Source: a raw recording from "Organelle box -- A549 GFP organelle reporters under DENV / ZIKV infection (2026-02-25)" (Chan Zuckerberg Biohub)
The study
Live A549 human lung adenocarcinoma cells, each well carrying one GFP-tagged organelle marker, were imaged in 3D every 6 h on a spinning-disk confocal in two uninfected wells, a Dengue-infected well and a Zika-infected well. The collection pairs organelle reporters with label-free phase under each condition.

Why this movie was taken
It is one of 9 fields from the Zika well (D4) with this marker; 9 Dengue fields (C4) and 17 uninfected fields (A4, B4) share its layout and fixed contrast. It was not chosen for what it shows and may be uneventful. Left: GFP-tagged ATP1B3, a plasma membrane marker, as a maximum projection that may not span the cells' whole depth, shown with gamma 0.7; the brightest parts can saturate. Right: label-free phase reconstructed from brightfield, one plane. 0.352 µm per pixel. Four frames, at 0, 6, 12 and 18 h after the first frame; filming began a few hours after virus was added (exact delay and dose not given). No channel reports which cells are infected. Cells can move, divide or detach unseen between frames. Bleaching, drift and focus are uncorrected. Fields of one well may overlap and are not independent replicates.

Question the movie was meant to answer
In a Zika-exposed well, do the ATP1B3-GFP signal, cell shape, phase texture or cell number change over 18 h, and if so how, and does any change differ from that in uninfected or Dengue wells?

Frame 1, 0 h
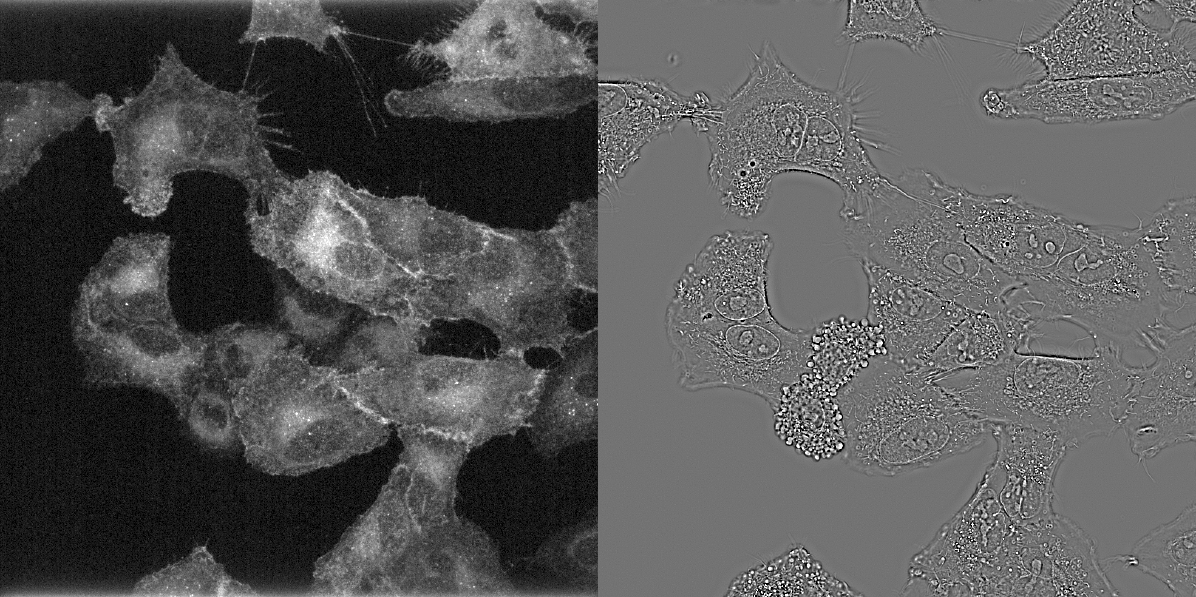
These A549 cells are spread and loosely epithelial, and each carries GFP on ATP1B3, the β3 subunit of the Na⁺/K⁺-ATPase. The β subunit helps the catalytic α subunit fold, and only assembled α:β pairs leave the ER (PMC8192048). The assembled pump then passes through the Golgi to the surface, where it exports Na⁺ and imports K⁺, sustaining ion gradients and cell volume. Zika, known from other work, enters by endocytosis, then replicates on and buds into ER membranes, so it could disturb pump delivery, cell volume or survival. The later frames test for such changes, though nothing here identifies infected cells.

At this start, a few hours after virus was added, most cells look intact and cover about 60% of the field. ATP1B3 marks ruffled margins and thin filopodia or retraction fibres, and is brightest along cell contacts, where two membranes meet edge-on. A diffuse patch beside several nuclei is probably reporter in the Golgi and recycling endosomes, though thicker cell bodies could add to it in projection. Phase shows flat cells with clear nuclei and nucleoli, separated by open substrate.

The exceptions are two adjoining cells packed with refractile beads, with only dim ATP1B3 over them, and a third beaded cell cut by the field's lower edge. They are probably contracted, blebbing cells, perhaps not yet fully spread. Similar cells occur in the uninfected wells at this time, so beading alone is not a sign of Zika or of death.

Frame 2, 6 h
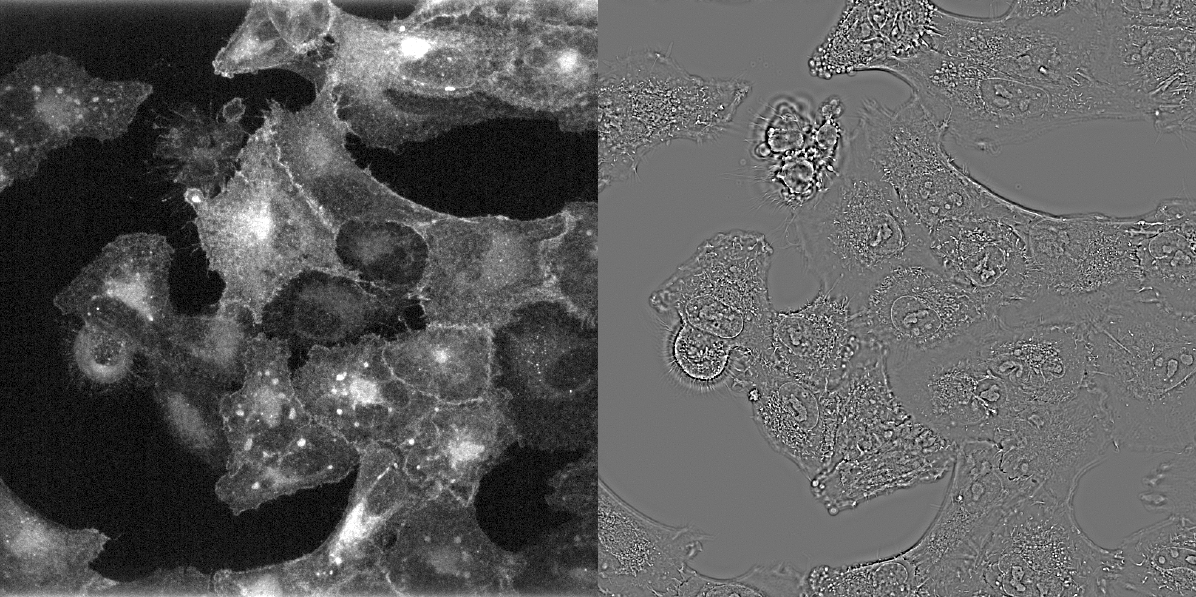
The cells have repacked, and several now hold more ATP1B3 internally. Spreading and migration have brought them into broader contact, covering about three quarters of the field, although identities cannot be followed reliably across six hours. In the lower group and the isolated upper-left cell, ATP1B3 now fills large bright spots as well as the patch beside the nucleus, where only fine puncta were clear before. In an upper cell it has built an intense, irregular mass against the nucleus, with smaller spots along the nuclear rim. These could be endosomes or lysosomes holding internalised pump, or reporter held up in the Golgi or in clustered ER. In Zika-infected HeLa cells, ER gathers at several sites before converging beside the nucleus (PMC10754076), so Zika is a candidate, but reporter overload would look similar. Margins and contacts stay labelled, so much reporter is still at the surface. Dim cells beside bright ones suggest uneven expression.

A lobed, refractile cell or cluster has rounded up, leaving retraction fibres, and is probably dying; its weak signal may partly reflect height beyond the projection. A smooth round cell could instead be entering mitosis. Where the beaded pair lay, two flat, similarly dim cells now show clear nuclei, so the pair has probably respread, although replacement by neighbours cannot be excluded.

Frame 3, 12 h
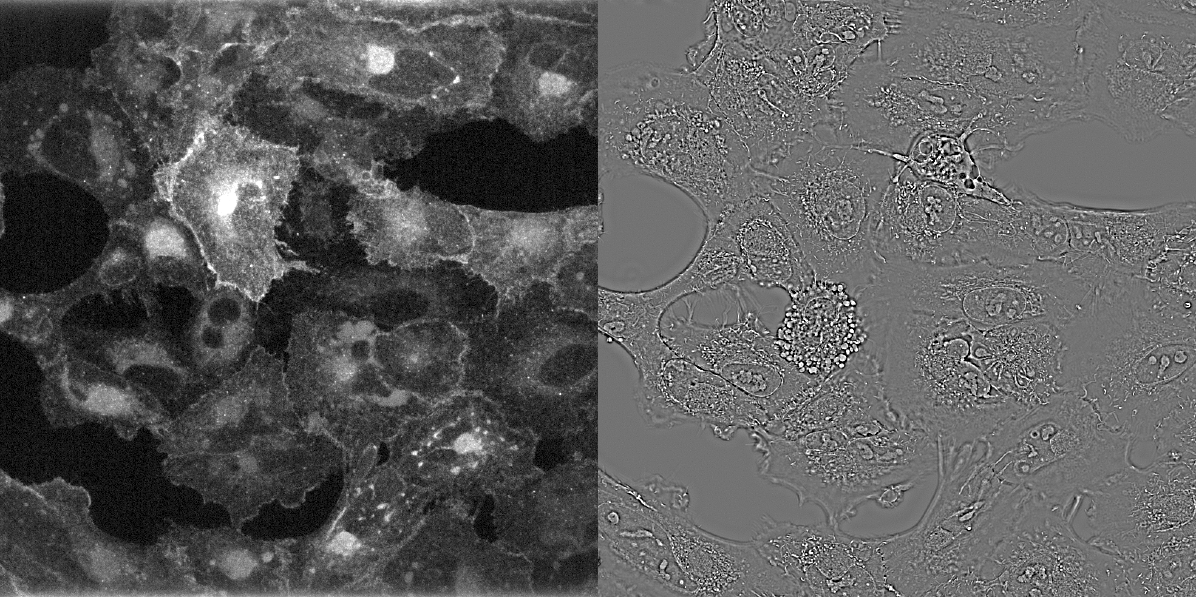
ATP1B3 is gathering into compact, rounded masses beside the nucleus in several cells, while the layer keeps spreading and damage stays patchy. In the upper cell, recognisable by its nuclear outline and rim spots, the irregular mass has become a smooth one about 10 µm across, pressed against the nucleus. The bright central cell and several dimmer neighbours hold similar masses. The large bright spots in the lower group are less prominent, although another cell holds many small ones, so internal reporter is being consolidated in some cells rather than cleared overall. The masses may be Golgi and recycling endosomes, overloaded reporter, or clustered ER; merging of scattered ER clusters beside the nucleus is known in Zika-infected HeLa cells (PMC10754076). ATP1B3 still outlines ruffles and contacts, but the typical cell is dimmer, partly perhaps because spread cells are thinner.

One compact cell is packed with refractile beads. Its two round spaces free of ATP1B3 are probably nuclei, since phase shows a nuclear outline at the larger one, rather than Zika-induced vacuoles. A second, shrunken refractile cell trails thin processes, probably from retraction. The earlier lobed cluster is no longer at its former site, and the smooth round cell's site holds flat cells, so detachment, movement or division remains possible.

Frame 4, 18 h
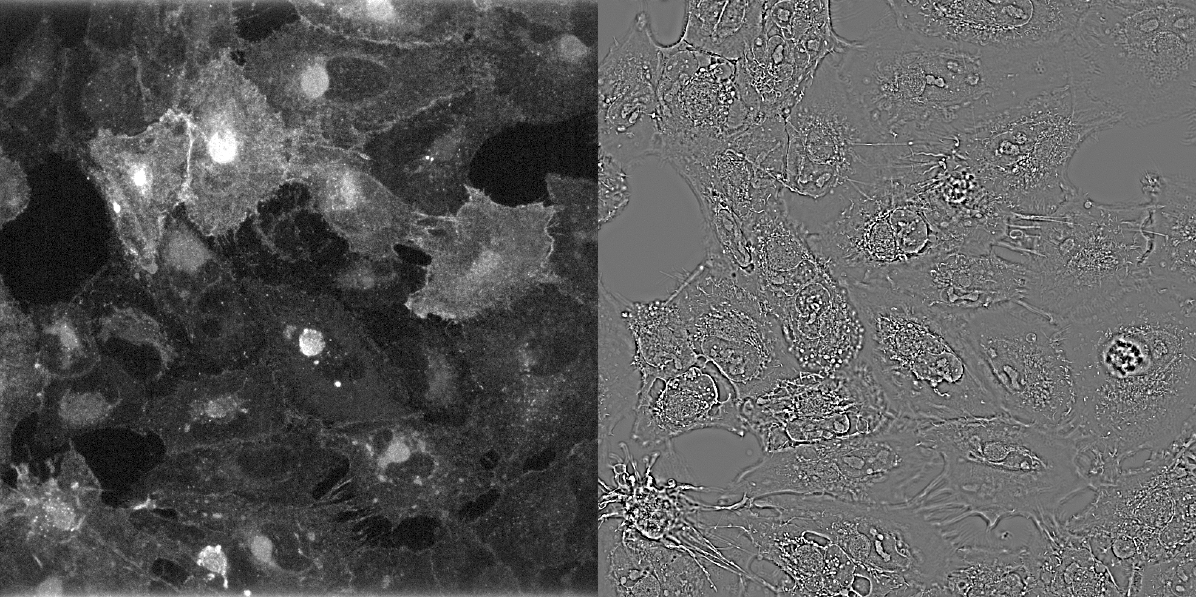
Most cells are now dimmer for ATP1B3, and what remains inside is concentrated in compact juxtanuclear masses, while the layer closes over more than nine tenths of the field. The typical cell's signal is about a third below its level at 6 h, and contacts between dim cells are faint. A few bright cells keep sharp contacts and ruffles, so surface pump is not lost everywhere. In the three uninfected fields compared, spreading was similar but typical brightness held or rose and contacts stayed bright, so spreading or bleaching alone is an unlikely cause. Reduced synthesis or delivery of the pump, or faster degradation, would fit.

The upper cell keeps its rounded mass, now dimmer, against an indented nucleus. The brightest sphere, about 9 µm across, lies in the granular cytoplasm beside a dim cell's nucleus, without a refractile body there in phase; it is probably another internal mass, not an apoptotic body. Where one bright cell stood, two now share a strongly labelled contact; they could be daughters of an unseen division, or one may have migrated in.

At lower left, a contracted cell has left many retraction fibres and is probably dying. Two compact, dark-beaded bodies elsewhere, one near the earlier shrunken cell's site, are probably apoptotic remains. The beaded cell has flattened, with beads mainly along its edge; its paired ATP1B3-free spaces persist, so it has probably respread rather than died.

Zika may contribute to the dimming and masses, but without infection labelling this one well cannot prove it.

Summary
ATP1B3 helps the Na⁺/K⁺-ATPase leave the ER and reach the surface, where the pump maintains ion gradients and cell volume. At 0 h, spread A549 cells carried it on ruffles, fine protrusions and contacts, with a diffuse patch beside several nuclei. Two adjoining cells, and one at the field edge, were beaded. By 6 h, the cells had closed ranks, some held ATP1B3 in large internal spots, and an upper cell had an irregular mass against its nucleus. By 12 h that mass was smooth and rounded, about 10 µm across, and several other cells held similar ones. The masses persisted at 18 h, while most cells were dimmer and their contacts less distinct. Cells kept spreading, from about 60% to over 90% of the field, perhaps helped by division or immigration. Damage stayed scattered: a lobed refractile cell or cluster at 6 h, a shrunken one at 12 h, and a contracted cell and two compact bodies at 18 h. Beaded cells probably respread. Most cells remained attached.

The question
Yes for ATP1B3, with the cause unproven. Median signal over cells fell by about 30% from 0 to 18 h here and by nearly half in a second Zika field, but rose by about 10–35% in three uninfected fields from two wells. Compact masses and internal spots became frequent in both Zika fields; automated mass counts rose from 3 to 13 here (5 to 10 in the second), without a sustained rise in the uninfected fields, where such hits lay mostly at margins. One Dengue field also developed some masses by 12 h and dimmed after 12 h, more mildly. Similar dimming was absent from uninfected fields, so bleaching or spreading alone is an unlikely explanation, but one Zika well cannot separate virus from well-to-well differences. Spreading, a granular phase texture with clear nuclei, and beading also occur in uninfected wells, so they are not specific to Zika. There is no visible net cell loss; in other A549 work with Zika, rounding lowered impedance only from about 24 h after infection (PMC9431523). Infected cells cannot be identified.

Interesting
1. Spots and irregular masses at 6 h give way in some cells to smooth juxtanuclear masses that press on the nucleus. This resembles the merging of ER clusters into a perinuclear replication compartment in Zika-infected HeLa cells, which rises from about 16 h after infection (PMC10754076). Newly made ATP1B3 could be held there, but Golgi and recycling endosomes or overloaded reporter remain possible. Staining for GM130, calnexin, Rab11 and Zika NS3 or envelope, in infected and control wells, would separate these.

2. Surface and contact ATP1B3 dims as the masses persist, consistent with poorer delivery, reduced synthesis or faster degradation of the pump. Surface biotinylation or antibody labelling, with a nuclear infection reporter, would show which and whether infected cells dim first.

3. The beaded cell at 12 h keeps its paired ATP1B3-free spaces, probably nuclei, as it flattens by 18 h, so beading is probably reversible. An isolated uninfected cell also appeared beaded at 0 and 12 h and flatter at 6 and 18 h, which weakens a viral or lethal reading. Imaging every few minutes with a nuclear label and a caspase dye would tell.

